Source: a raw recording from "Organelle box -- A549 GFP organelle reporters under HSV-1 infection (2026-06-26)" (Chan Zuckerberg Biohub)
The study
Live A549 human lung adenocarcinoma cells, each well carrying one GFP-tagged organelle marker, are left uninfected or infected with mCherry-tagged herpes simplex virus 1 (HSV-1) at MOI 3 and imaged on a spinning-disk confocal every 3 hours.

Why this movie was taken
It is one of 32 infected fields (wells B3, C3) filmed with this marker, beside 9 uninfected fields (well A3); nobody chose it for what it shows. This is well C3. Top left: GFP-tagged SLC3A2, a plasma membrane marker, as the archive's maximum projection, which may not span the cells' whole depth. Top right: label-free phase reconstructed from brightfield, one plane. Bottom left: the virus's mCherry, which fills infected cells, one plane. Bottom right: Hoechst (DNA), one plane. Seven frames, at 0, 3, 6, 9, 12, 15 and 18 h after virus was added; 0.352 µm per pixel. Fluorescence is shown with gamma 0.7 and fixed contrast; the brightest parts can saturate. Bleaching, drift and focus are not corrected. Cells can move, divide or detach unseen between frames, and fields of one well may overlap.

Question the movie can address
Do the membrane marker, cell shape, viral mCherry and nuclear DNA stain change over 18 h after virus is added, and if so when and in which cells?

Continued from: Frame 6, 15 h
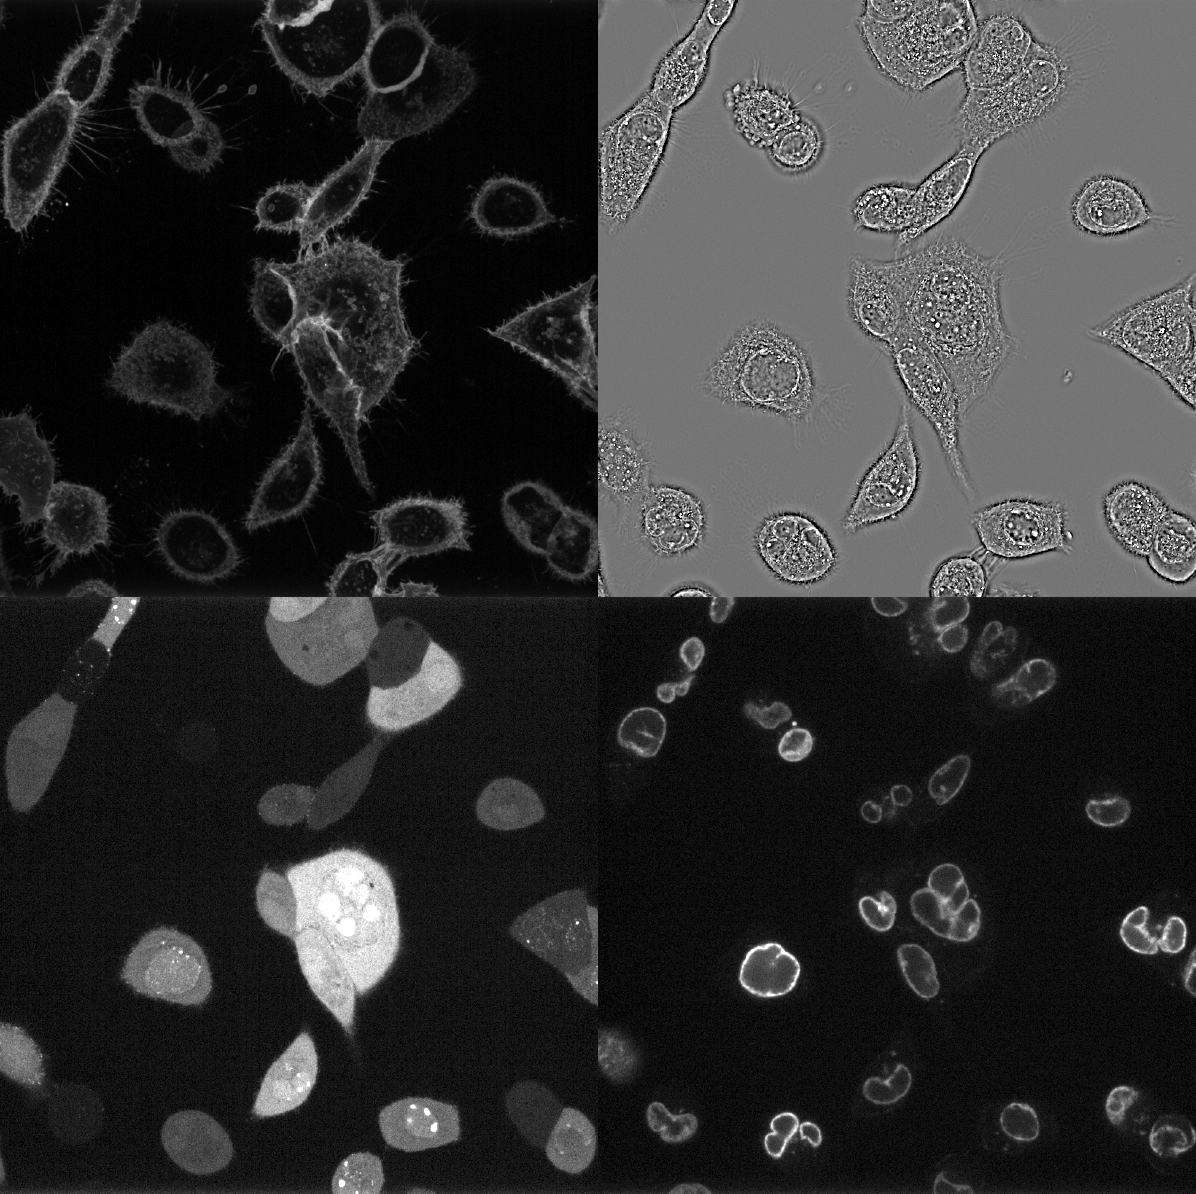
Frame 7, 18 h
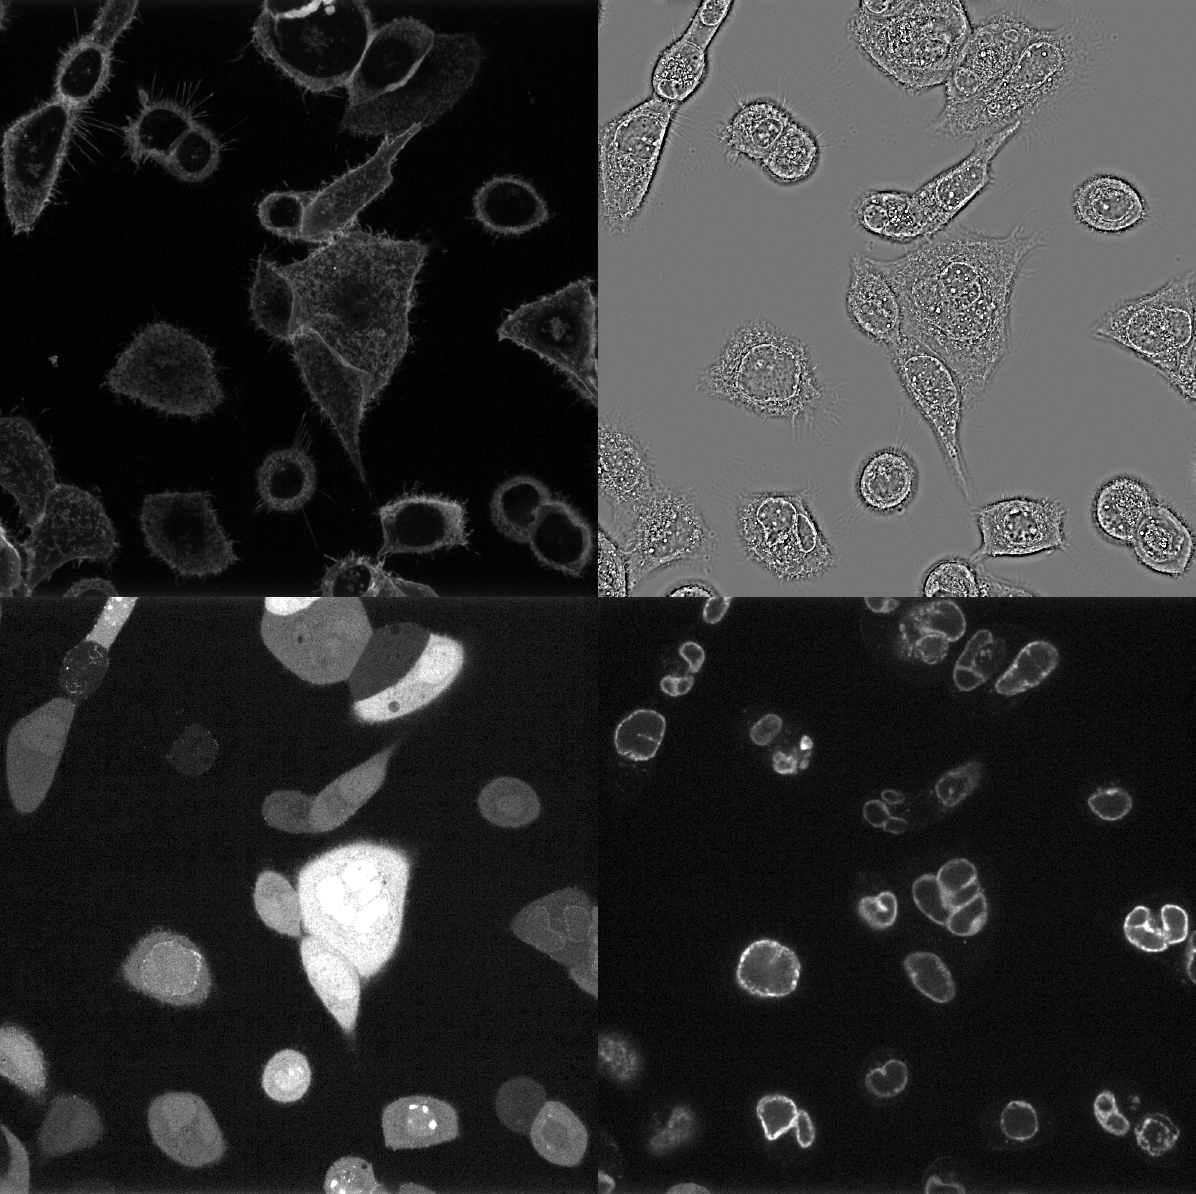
Infection is now advanced in most cells, yet they keep distinct, SLC3A2-lined outlines. mCherry saturates the display over the central cell's nuclear bodies, so any further rise there cannot be read. The spindle cell and the lower-left cell climb steeply, while the mid-left cell has stopped rising. Steps in mCherry across shared borders still argue against further fusion. The thick SLC3A2 ridges beside the central cell thin, probably because flattening membranes overlap less; bleaching or reduced surface protein is possible.

In the mid-left cell, mCherry puncta now bead the nuclear rim and Hoechst there turns patchy; mCherry also lines the nuclei of the triangular right-edge cell. This fits viral assemblies gathering at the envelope, where capsids are known to exit, but egress itself is not resolved. In the outer cell of the lower-right pair, positive since 6 h, chromatin has broken into a coarse network of clumps, from advanced viral remodelling or early death.

Adhesion still diverges: the bright oval cell below centre rounds into a ball trailing retraction fibres, while the round lower and lower-left cells spread.

In the upper-left pair, the weakly positive cell's nucleus breaks into bright clumps. That revives death as an explanation, although its SLC3A2 outline remains intact; its partner still shows no mCherry.

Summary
SLC3A2, a nutrient-transporter and integrin partner, marks the surface of A549 cells while HSV-1 takes over their gene expression and nuclei. At 0 h most cells are flat and joined, without detectable mCherry. By 3 h many have contracted and separated, leaving retraction fibres, while mCherry is at most barely detectable in one. At 6 h a first group clearly expresses viral mCherry, Hoechst lies at the nuclear rim and in clumps in several of them, and a central cell holds three nuclei where three cells lay at 0 h, probably by fusion. A second group becomes clear at 9 h, and most cells are positive by 12–15 h, when several early cells level off. Foci grow over the nuclei of some cells as chromatin becomes a thin rim or hollow lobes, fitting viral replication compartments that push host DNA outward. By 18 h the central cell's nuclei saturate the mCherry display, and one weakly positive cell's nucleus has broken into bright clumps, probably dying. Most cells keep an SLC3A2 outline, and several have spread again, so infection has not simply abolished adhesion.

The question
Yes, for all four, with different certainty. mCherry rises cell by cell, clearly from 6 h (6, 9, 15 and 18 h frames). Hoechst shifts to rims, first in early positive cells: about one in six outlined nuclei at 6 h and two-thirds by 15–18 h, against 0–6% in three uninfected fields. Shape changes earlier: cell cover falls from about 59% to 42% of the field by 6 h, including in cells without mCherry, then some cells respread while others round. The uninfected fields instead grow from 61–65% to nearly full cover, with mitoses; two other infected fields also retract, mainly between 3 and 9 h. Contraction and chromatin rims therefore go with infection, although treatment differs by well. SLC3A2 stays at the surface but dims by more than half per covered area; uninfected fields ranged from about a quarter loss to a slight gain, so bleaching alone is unlikely. Incomplete projection depth still prevents calling this protein loss, and 3 h gaps hide exact onsets.

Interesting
First, early contraction precedes detectable mCherry, and some cells respread while expressing it. Its absence from uninfected fields points to the virus or its inoculum, through entry signalling, undetected early gene expression or something in the stock. I am confident of the sequence, less of the cause. Mock inoculum and UV-inactivated virus, with myosin inhibition and faster imaging, would test it.

Second, onset does not predict viral output: the upper outer cell starts at 9 h yet overtakes the mid-left and right-hand oval cells, positive at 6 h, which level off much lower. Genome number or host state may set the ceiling. The ranking is fairly secure, though it comes from one optical plane. Counting incoming genomes and tracking whole-cell mCherry would test it.

Third, three cells at 0 h become two outlines at 3 h and one three-nucleus cell at 6 h, evenly filled with mCherry that the spiky partner lacked at 3 h. Early fusion is the best reading, yet later borders stayed sharp, so it was limited. CD98hc is itself implicated in virus-driven fusion, since antibodies to it can enhance or inhibit cell–cell fusion [PMC8146395], but nothing here shows its role. Confidence is moderate; overlap or engulfment between frames remains possible. Mixing differently labelled cells, imaging every few minutes and blocking viral gB would test it.

